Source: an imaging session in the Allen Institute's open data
# Motor cortex follows an approaching reward whether or not the conditioned neuron bursts

A mouse in this experiment was meant to earn water by activating one neuron in its motor cortex. It collected 85 rewards in 98 trials, which looks like mastery. Yet the neuron was hardly more active during the task than at rest, and about a quarter of the rewards arrived without a clear burst from it. Noise in its fluorescence, helped by weak activity, kept nudging the water spout towards the mouse.

This partly separates two things the task is meant to bind together: the neuron firing and the reward approaching. The surrounding excitatory cells followed the reward. They held a waiting state, carried a rough measure of how close the spout was, and reached the same level before water that the chosen cell had done little to earn.

## The circuit and the task

Layer 2/3 of motor cortex is a recurrent network of excitatory pyramidal cells and inhibitory interneurons. It combines input from sensory cortex, frontal cortex and thalamus, and feeds the deeper layers that send commands to the brainstem and spinal cord. A brain-computer interface asks whether reward can single out one cell in such a network. In published work with this task, the chosen or "conditioned" neuron raised its activity 2.2-fold within 40 trials on average, while most other cells changed little (Daie and colleagues, 2026, bioRxiv preprint).

Here, 498 putative excitatory neurons were imaged 150 µm deep in the primary motor cortex of one 15-week-old female mouse, across a field about 0.8 mm wide. They expressed GCaMP6s, a slow calcium indicator that brightens after spikes. The same images show the neuropil, the mesh of axons and dendrites between cell bodies. Activity of single cells is given in standard deviations (SD) of each cell's own signal.

Each trial began with a cue: the spout withdrew and a tone sounded. Whenever the conditioned cell's fluorescence crossed a threshold, the spout stepped closer, faster for brighter signals. Thirteen steps within ten seconds brought it to the reward position, where a lick released water. After a pause for drinking, the cell had to stay below threshold for half a second, and the next cue followed 1.5 s later. The task lasted 16 minutes, with about five minutes of rest on either side. The brightness needed for full speed was raised three times, but the threshold for moving at all stayed fixed.

The conditioned cell needs one caution. It appeared as several faint fragments, and its signal correlated at about 0.8 with the neuropil immediately around it, against 0.4 with the whole field. It was a local source of large calcium events, but it may have been a cell body partly out of focus, or a dendrite.

## The spout arrived by two routes

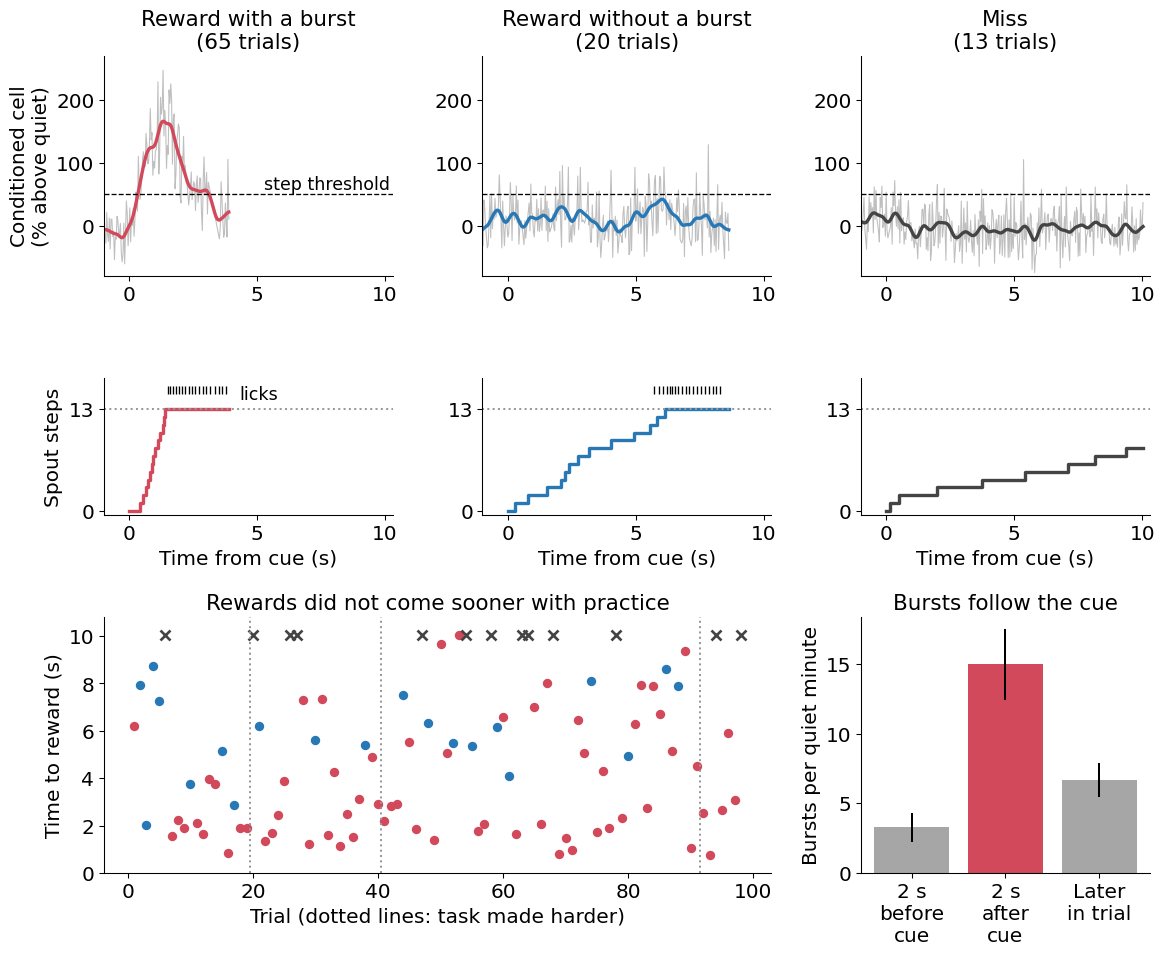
On 65 trials the conditioned cell produced a burst, meaning that its smoothed fluorescence rose at least two-thirds above its quiet level. The spout then rushed in, typically arriving 1.0 s after the burst began and 2.6 s after the cue. Every trial with a burst was rewarded.

On 20 other rewarded trials there was no burst, and the spout crept in over a median of 5.9 s. The count depends on where the line is drawn, ranging from 11 to 29 for nearby definitions. Even on the 13 misses, when the cell stayed nearly flat, the spout covered a median of nine of its 13 steps. Across the session, 51% of all steps occurred while the cell's smoothed signal was below threshold.

The cause is almost certainly photon noise. The threshold lay 50% above the quiet level, and single images of the cell fluctuated by about 30%, as did those of other cells. On misses, 5.5% of images crossed the threshold. These fluctuations barely carried over from one image to the next, whereas a real calcium signal lasts for many. In a model of the spout, such noise alone won only about one trial in eight. Weak firing lifted it over the threshold more often, and on 12 of the 20 slow trials even the smoothed signal crossed briefly. The slow rewards were thus a joint product of slight activity and chance.

## The conditioned cell had good timing but showed little learning

The cell burst 5.0 times per minute at rest beforehand, 5.6 times during the task and 4.8 times afterwards. Its mean fluorescence in the task matched the earlier rest to within 1% and was 10% above the later rest, although the whole field was dimmer in both rests. Played through an approximate model of the spout, the earlier resting activity would have won about 83% of trials, and the later resting activity 51%. The mouse's actual 87% is therefore weak evidence of control.

What the task did organise was when the bursts came. Counting only time when the cell was quiet and free to start one, it produced 3.3 bursts per minute in the two seconds before the cue and 15.0 in the two seconds after. Later in the trial the rate fell to 6.7, about its resting value. Much of the dip before the cue was built in, because the task waited for the cell to fall silent. The same rule applied to shuffled activity gave about four bursts per minute before the cue and eight after, but never as many after the cue as the real cell. The start of a trial did briefly favour a burst.

This timing did not sharpen. The three thirds of the session contained 13, 12 and 10 bursts just after the cue, and yielded 29, 28 and 28 rewards. Had the task stayed at its easiest setting, the modelled time to reward would have been 4.2, 4.7 and 4.7 s.

Two observations point the other way. The first six trials lasted a median of 7.6 s and the next thirteen only 2.1 s, which could be very fast learning or simply the mouse settling in. The cell's signal in the second before reward also grew, from 53% above quiet in the first third to 72% in the last. That trend exceeded those of about nine in ten other cells, but it was unreliable once baseline drift was removed (p = 0.11). A harder task also demands a larger signal before any reward. The experimenter's own note on the session was "slow learning".

The likeliest account is that the cell inherited its timing from input tied to the start of the trial, perhaps shaped by earlier training. A guess at why it changed so little is that the pressure was mild: 20 of the 33 trials without a burst still brought water, only about three seconds later.

## Most cells keep a place in the reward cycle

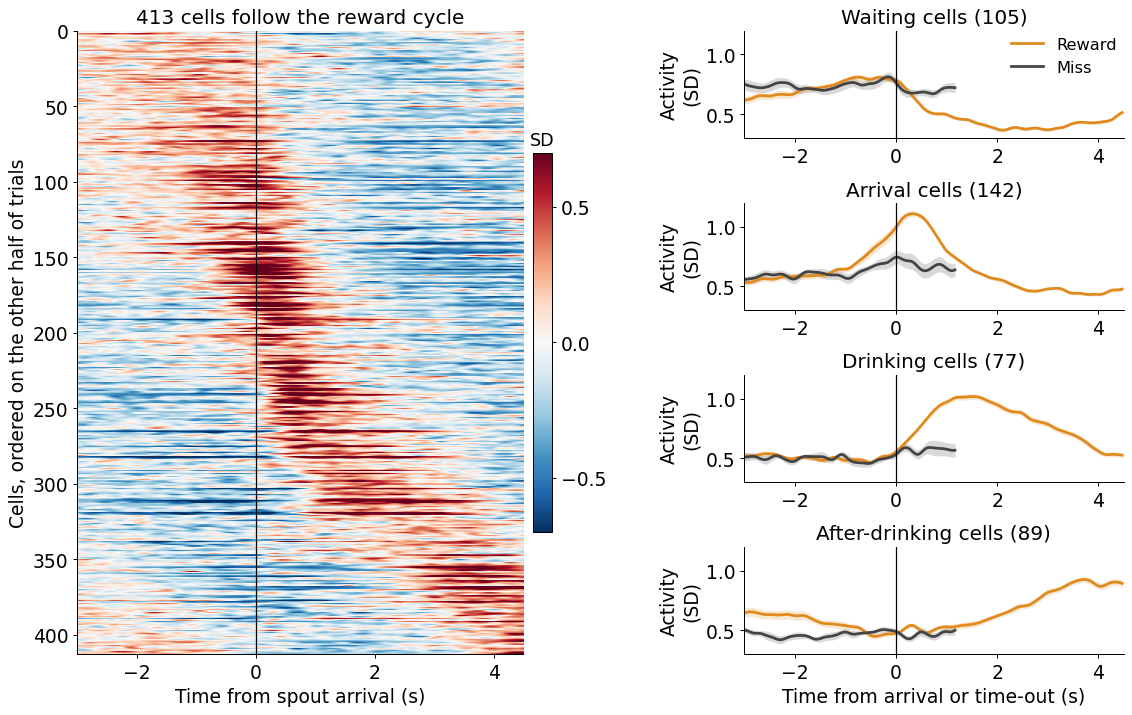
Of the 498 cells, 413 (83%) varied with the spout's arrival more than expected from time-shifted data. The figure stayed at 79–80% under other corrections for neuropil light, and was 89% among the cells with the cleanest calcium events. Their order of activation, found on half the trials, held on the other half. The peaks form a continuum, which can be divided for convenience into four groups.

The 105 waiting cells rose around the cue, from 0.48 to 0.78 SD, and stayed up for as long as the spout was on its way. On misses they averaged 0.74 SD through the long wait and barely dropped at the time-out, which the mouse may not have noticed. Reward brought them down to 0.39 SD. The 142 arrival cells began climbing about a second before the spout arrived and peaked 0.3 s after it. The 77 drinking cells peaked at 1.5 s, within a lick bout that ran at seven licks per second for about 2.7 s. The 89 after-drinking cells peaked at 3.7 s, when the tongue had usually stopped and the next cue had yet to sound.

The cycle belongs to the population more than to any member. For the median modulated cell, the average time course explained only 2% of the variance on single trials, partly because the signals were noisy. Only 77 cells exceeded 10%.

The sequence probably reflects the chain of postures and mouth movements that goes with waiting, reaching with the tongue, drinking and stopping. Movement-related activity is widespread in the mouse brain and stronger in motor-associated regions (Wang and colleagues, 2025, Nature Neuroscience). Only tongue contacts were measured here, so the waiting cells might mark a reward still outstanding, a held posture that drinking interrupts, or both.

## The rise before reward does not need the burst

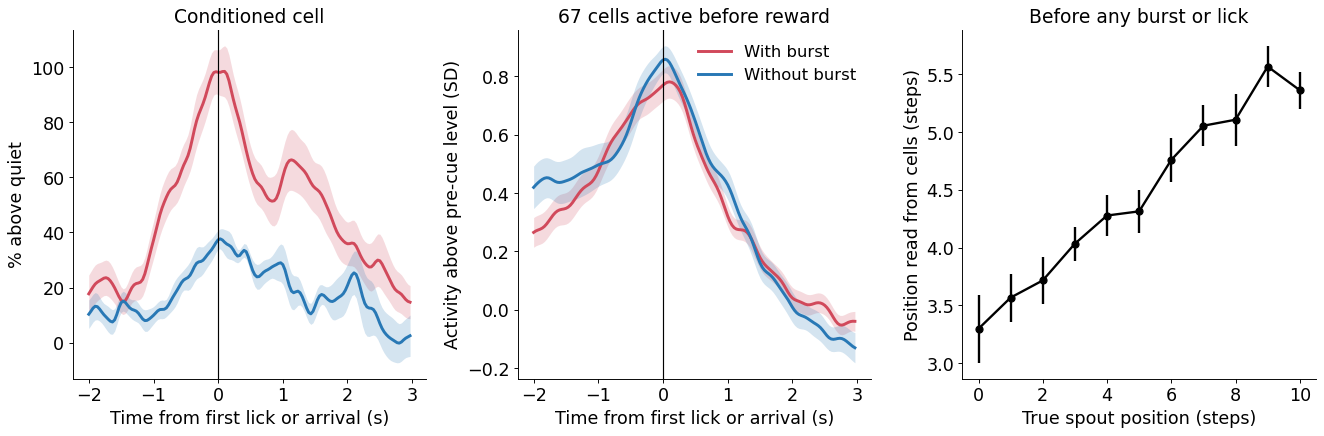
Cells that become active just before reward are natural candidates for the ensemble that drives the conditioned neuron. The slow rewards put this to a test. Sixty-seven such cells were identified on half of the burst trials. On the remaining burst trials they stood 0.64 SD above their pre-cue level in the last second before the spout arrived or the tongue first touched it. On trials without a burst they stood at 0.63 SD. Over the same interval, the conditioned cell was roughly 70% above its quiet level in the first case and 23% in the second.

About half of the rise in these cells was a plateau that began at the cue and was present on misses too. The rest was a final climb as the spout closed in. After long waits, this climb added 0.40 SD with a burst and 0.25 SD without, a difference within chance.

Across all cells, the patterns preceding the two kinds of arrival correlated at 0.71. Random divisions of the trials gave 0.82, so the patterns were similar without being identical. One difference lay in behaviour: the tongue touched the spout before its final step on 85% of slow arrivals, against 26% of burst-driven ones. Licks that missed the spout went undetected and may contribute to the final climb.

The network also tracked the creeping spout before any burst or recorded lick. In 58 trials with such a quiet wait, the population predicted the spout's position on held-out trials with a correlation of 0.50, partly because both changed as time passed. A correlation of 0.32 remained after allowing for elapsed time, trial number and the conditioned cell's signal, higher than in any of 200 time-shifted controls. The readout was coarse, spanning about two steps for ten real ones. It was also thinly spread, since only three cells were convincing on their own.

In the published apparatus, a pole on the spout lets the whiskers sense its approach. Touch relayed from somatosensory cortex, together with preparation to lick, is therefore a plausible source. Whatever the source, much of the activity that precedes reward in this patch of cortex accompanies the wait and the spout's approach, and is not sufficient to make the conditioned cell burst.

## Bursts come with little warning

The cue reached this cortex on good and bad trials alike. It brightened the neuropil by 4.4% on average and, on trials slow enough to see its effect alone, excited 55 cells and suppressed 13. The neuropil response was 5.0% when a burst followed within 1.5 s, 4.5% on other rewarded trials and 3.2% on misses, differences that were within chance. Population activity in the second before the cue predicted neither an early burst nor a miss.

A faint sign did appear closer to the event. In the half second before 23 bursts that came late in a trial, the neuropil rose by 1.7% and cells active before reward rose by 0.16 SD. At other moments of waiting, neither changed (p below 0.02 for both comparisons). No individual cell gave a reliable warning.

This suggests that a broad, weak increase in drive, perhaps from arousal or the start of a movement, makes a burst more likely. The deciding input probably comes from cells outside the imaged plane. Daie and colleagues found that learning-related changes in connectivity were concentrated in cells active before the trial. The lack of any pre-cue prediction here would fit a circuit in which that route had not formed, although 98 trials could easily hide a weak effect.

## A miss lingers in the neuropil more than in performance

One trial said almost nothing about the next. Successive trial durations correlated at 0.06, and 10 of the 12 trials that followed a miss were rewarded, close to the overall rate.

The neuropil did carry a trace. In the second after the spout arrived, it stood 16.1% above baseline when the previous trial had been a miss and 12.7% otherwise. This resembles a signal for unexpected reward, but the neuropil was already elevated before the cue, at 4.1% against 0.4%. Allowing for the level before arrival, the wait, licking and the presence of a burst left a marginal difference (p = 0.05). Unrelieved arousal or continued movement is the simpler explanation.

The neuropil was also brighter at rewards without a burst than at rewards with one, 15.8% against 12.2%, despite nearly equal numbers of licks. Nearly all of that gap had opened in the second before the spout arrived, so earlier reaching with the tongue may account for it. The response to reward gave no sign of favouring trials on which the conditioned cell had done the work.

## The task brings its own pattern of co-activity

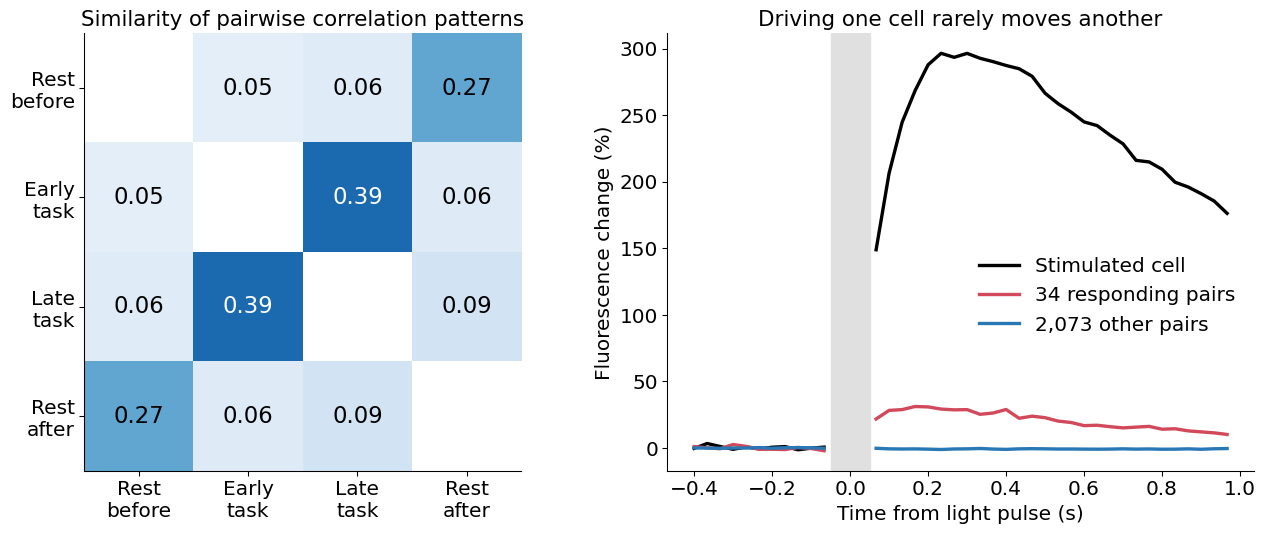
Pairs of cells were weakly correlated, at about 0.01 on average, or 0.07 before shared neuropil light was subtracted. Which pairs did fluctuate together depended on the situation. The pattern of correlations early in the task matched that late in the task at 0.39. The two rest periods, separated by the entire task, matched at 0.27. Task and rest matched at only 0.05 to 0.09, even when minutes apart. Removing the average responses to cue, reward and licking left that mismatch in place.

Much of the resting pattern was probably not neural. Its largest fluctuation dimmed as many cells as it brightened while leaving the neuropil almost unchanged, as expected if the brain shifts slightly in focus. Without it, the match between the two rests fell to 0.14. The task's pattern was barely affected, and so was the share of cells that followed the reward cycle.

The conditioned cell was also more closely tied to the field during the task, although no other cell correlated with it above 0.31. The population predicted 16% of its variance then, and under 10% at rest. Its apparent partners were largely cells that shared its schedule.

Shared inputs that come with waiting, reaching and drinking are the probable source of the task's pattern. The resting pattern is too faint, and too mixed with movement, to say much about the wiring underneath.

## One cell's firing rarely moves another

Before the task, 50 cells were stimulated in shuffled order, about 20 times each, with brief laser pulses acting on the light-gated channel ChRmine. The target of each pulse, inferred from the response, brightened by a median of 278%. The other cells in the set mostly ignored it. Among 2,107 testable pairings of a stimulated and an observed cell, 34 (1.6%) showed a reliable effect. All were increases, with a median of 17%.

Sixteen of the 34 ran in both directions. That could reflect reciprocal wiring, but it is also what light spilling between adjacent cells would produce. Calcium imaging misses inputs that cause no spikes and detects inhibition poorly, and changes below about 7% were lost in the noise, so the figure is not a count of synapses. It does show that strong firing in one cell seldom makes another given cell fire reliably. The conditioned cell was not among these targets, but if it is typical, its bursts would have had few strong direct effects on the field.

## What this session suggests

In this one mouse, layer 2/3 showed a well-ordered cycle of waiting, approach and drinking, and a conditioned cell that was only loosely attached to it. The network reached the same level before reward when weak activity and noise brought the water. Conversely, bursts at rest came with a rise of only 0.03 SD in the cells active before reward, against more than 0.5 SD for bursts during trials. The most plausible reading is that the burst acted on its neighbours mainly through the outside world, by moving a spout that the mouse could sense and prepare to lick. Whether the easy rewards actually held back learning is a guess, which a session with the same cell and a higher threshold could test.

